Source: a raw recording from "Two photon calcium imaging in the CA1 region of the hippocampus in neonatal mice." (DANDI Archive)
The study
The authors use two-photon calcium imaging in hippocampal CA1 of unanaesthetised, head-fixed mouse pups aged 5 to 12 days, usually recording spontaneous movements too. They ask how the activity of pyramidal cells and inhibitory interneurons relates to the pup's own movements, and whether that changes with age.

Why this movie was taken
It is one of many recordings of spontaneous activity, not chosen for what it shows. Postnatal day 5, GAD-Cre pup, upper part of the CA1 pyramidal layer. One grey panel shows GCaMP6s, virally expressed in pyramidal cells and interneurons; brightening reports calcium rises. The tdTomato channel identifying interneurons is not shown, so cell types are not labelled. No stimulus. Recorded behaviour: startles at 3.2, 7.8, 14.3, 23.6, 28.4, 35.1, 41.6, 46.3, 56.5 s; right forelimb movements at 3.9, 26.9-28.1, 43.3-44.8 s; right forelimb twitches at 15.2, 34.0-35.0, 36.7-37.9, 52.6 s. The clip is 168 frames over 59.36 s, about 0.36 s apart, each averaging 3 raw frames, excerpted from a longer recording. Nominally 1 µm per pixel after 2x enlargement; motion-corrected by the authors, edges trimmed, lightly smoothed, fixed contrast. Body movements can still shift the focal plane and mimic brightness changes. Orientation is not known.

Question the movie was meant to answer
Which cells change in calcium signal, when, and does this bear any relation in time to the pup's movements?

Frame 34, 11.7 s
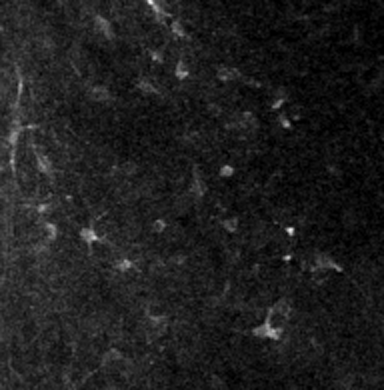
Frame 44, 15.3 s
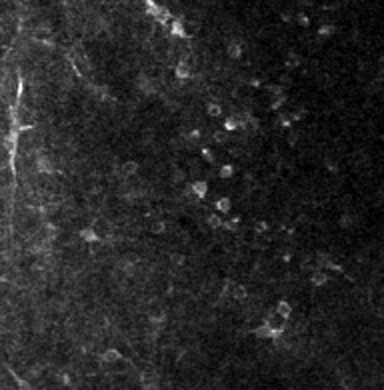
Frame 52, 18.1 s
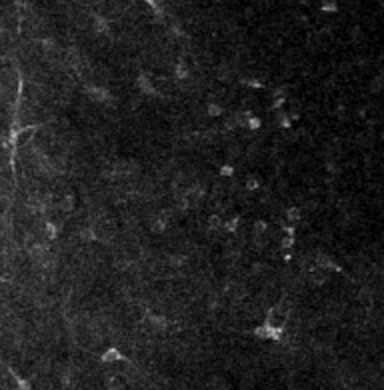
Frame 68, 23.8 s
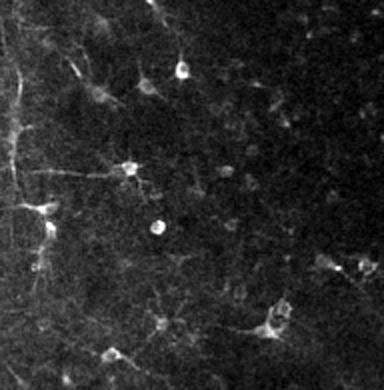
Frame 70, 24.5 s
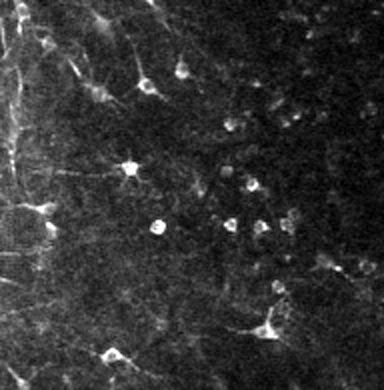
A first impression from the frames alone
A spatially dispersed group of neurons recurs together in four bouts and is largely absent from other startle bouts. Seen: the round soma and the tapering-process soma are bright together near 10.0, 23.5, 42.3-45.5 and 57.6 s. The thick-process neuron is visible or bright in each of these epochs, and the neighbour joins in the last three. The group is largely missing after the 14.3, 28.4 and 35.1 s startles, when the triangular soma and other cells respond. The bout after 46.3 s is mixed: the tapering-process and triangular somata are both bright. Inference: this may be a preconfigured assembly at P5, entered sometimes after a startle and once (22.0 s) with no listed movement before it, rather than random recruitment by sensory feedback. The members are not adjacent, so local signal spill is an unlikely explanation. The round soma is visible as a faint ring in place between events, so defocus alone does not explain its flares. Four events are few, and shared depth shifts could inflate the co-occurrence.

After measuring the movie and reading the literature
Same four hippocampal neurons recur in some bursts
In one minute of recording from a five-day-old mouse's hippocampus, three scattered neurons lit up together four times and a fourth joined three of those times, once almost alone with no recorded movement before it, but this is too few events to show a built-in group.

At postnatal day 5, CA1 is quiet between short population bursts, many following the pup's movements. The first reader saw four cells join the same bursts and skip others.

What is not shown comes first. A search over all triples, which pays for picking cells by eye, finds nothing beyond chance (p=0.86; p=0.43). Whether the cells are interneurons, and whether the group recurs in the full recording, cannot be tested here: the clip is 504 of 12,500 raw frames and lacks the tdTomato channel. 'Preconfigured' is therefore untested.

What is seen is clear. The round, tapering-process and thick-process cells rise together in 4 of 4 bouts, near 8.9, 22.0, 41.9 and 56.9 s, and the neighbour in 3 of 4. Only the round cell is exclusive, with 0 rises in the other 7 epochs; the tapering and thick-process cells each have 2 and the neighbour 1. The triangular cell, offered as a contrast, also fires in the first and last bouts.

The telling event is at 22.0 s. No movement is listed for 6.8 s, and 7 of 98 regions rise: six on the four cells, one nearby profile. A startle and a burst of 41 of 98 regions follow about 1.6 s later. This happened once.

I shuffled a table of cells against bouts, keeping each cell's count and each burst's size. Six of the 9 regions active at 22.0 s are active at both 41.6 and 56.5 s (expected 1.25, p=0.003). Some regions may be parts of one cell; after stricter merging, 4 of 6 remain (expected 0.9, p=0.004), while overlap with 56.5 s alone falls to p=0.05. Overlap with 41.6 s alone is not significant. The evidence leans towards a shared source, at about 60%.

Could the data handling produce it? It is a single plane, not a projection. Averaging three frames hides order below 0.36 s and could merge neighbouring events, but not create calcium rises 0.7-0.9 of full range in separate cells. Residual shift is at most 0.22 px and a steady soma does not change. The short excerpt can make four coincidences look like a rule.

Cause remains open: shared sensory or entorhinal input, an unscored movement (which the authors allow for), or coupled interneurons. The passages of the source paper I read describe recurring bursts, not same-cell recurrence. PMC9762703 already reports above-chance recurring patterns in CA1 at P3-4. This is a new example of a known kind; only the isolated pre-startle event is left as new.

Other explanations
1. Chance coincidence of cells in large bursts, picked by eye. For: the search-corrected tests are negative. Against: near-isolation at 22.0 s and the three-bout overlap (4 cells after strict merging, p=0.004). About 35-40%.

2. Shared bottom-up drive, including unscored movements (whisker, face, hindlimb) or input tied to the coming startle. It concerns the cause if the grouping is real. For: 3 of 4 bouts start 0.3-1.1 s after a startle and the other precedes one by about 1.6 s; the source says undetected movements such as whisking cannot be excluded; only startles and right-forelimb events are listed. Against: no sharp image instability at 22.0 s (z -1.5 to -2.0), but this measure misses several startles, so it excludes nothing. The most likely cause, about 50% if real.

3. Coupled or early-born GABA interneurons. For: three of four members bear processes. Against: no visible process on the round soma; tdTomato not available. Untested, about 25% if real.

4. Depth shift, motion or signal spill. Against: shift at most 0.22 px, stable reference soma, separate onsets and amplitudes, members roughly 40-180 px apart. The neighbour stays at 15% or less when the tapering cell is at 79%. Below 3%.

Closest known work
Nearest: PMC9762703 (passages opened). Two-photon imaging of mouse CA1 in vivo; recurring activation patterns ('motifs') tested against surrogates, 5.9±0.4 motifs per field at P3-4, each covering 17.8±1.2% of patterns. Same: recurring co-active CA1 cell sets in the first postnatal week. Differs: P3-4, and in the passages read motifs are not tied to startles and no set is followed firing nearly alone before one. What is left as new is that single event at 22.0 s, 1 of 1 in this clip.

PMC9363116 (source, passages opened): same bursts and movement locking; same-cell recurrence not found in the passages read.

PMC7486410 (passages opened): early-born GABA hub cells orchestrate neonatal bursts in slices and correlate with assemblies in adult CA1 in vivo. Differs: not neonatal in vivo; cell identity known.

PMC11082381 (abstract only): entorhinal drive of early sharp waves, a candidate shared input.

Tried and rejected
- Search over all triples with margins kept: negative (p=0.86; p=0.43). Pairs sharing at least 4 bouts: 91 against 82.6, p=0.21.
- Circular-shift null for quartets: positive in main (p=0.025, the named quartet is best) and in all five other movies; it ignores shared bursts, so it is not proof.
- Partial correlation on the population trace: another quartet becomes best in main.
- Group-specific triple statistic p=0.013 and pair sum p=0.023, hypergeometric p=2.7e-5 on 6 of 9: post hoc or assuming equal rates; discounted.
- Stricter ROI merging weakens 22.0 with 56.5 s to p=0.05; with the named cells removed, triple p=0.056.
- Profile (103,96), active at 22.0 s, does not return at 41.6 or 56.5 s, so it is not counted as a member.
- Fixed order: round leads at 22.0, 41.9 and 56.9 s; the tapering cell leads at 8.5-8.9 s. Rejected.
- Motion at 22.0 s: no shift; the stability measure is too weak to exclude an unlisted movement.
- First swap script failed; rerun as a check.

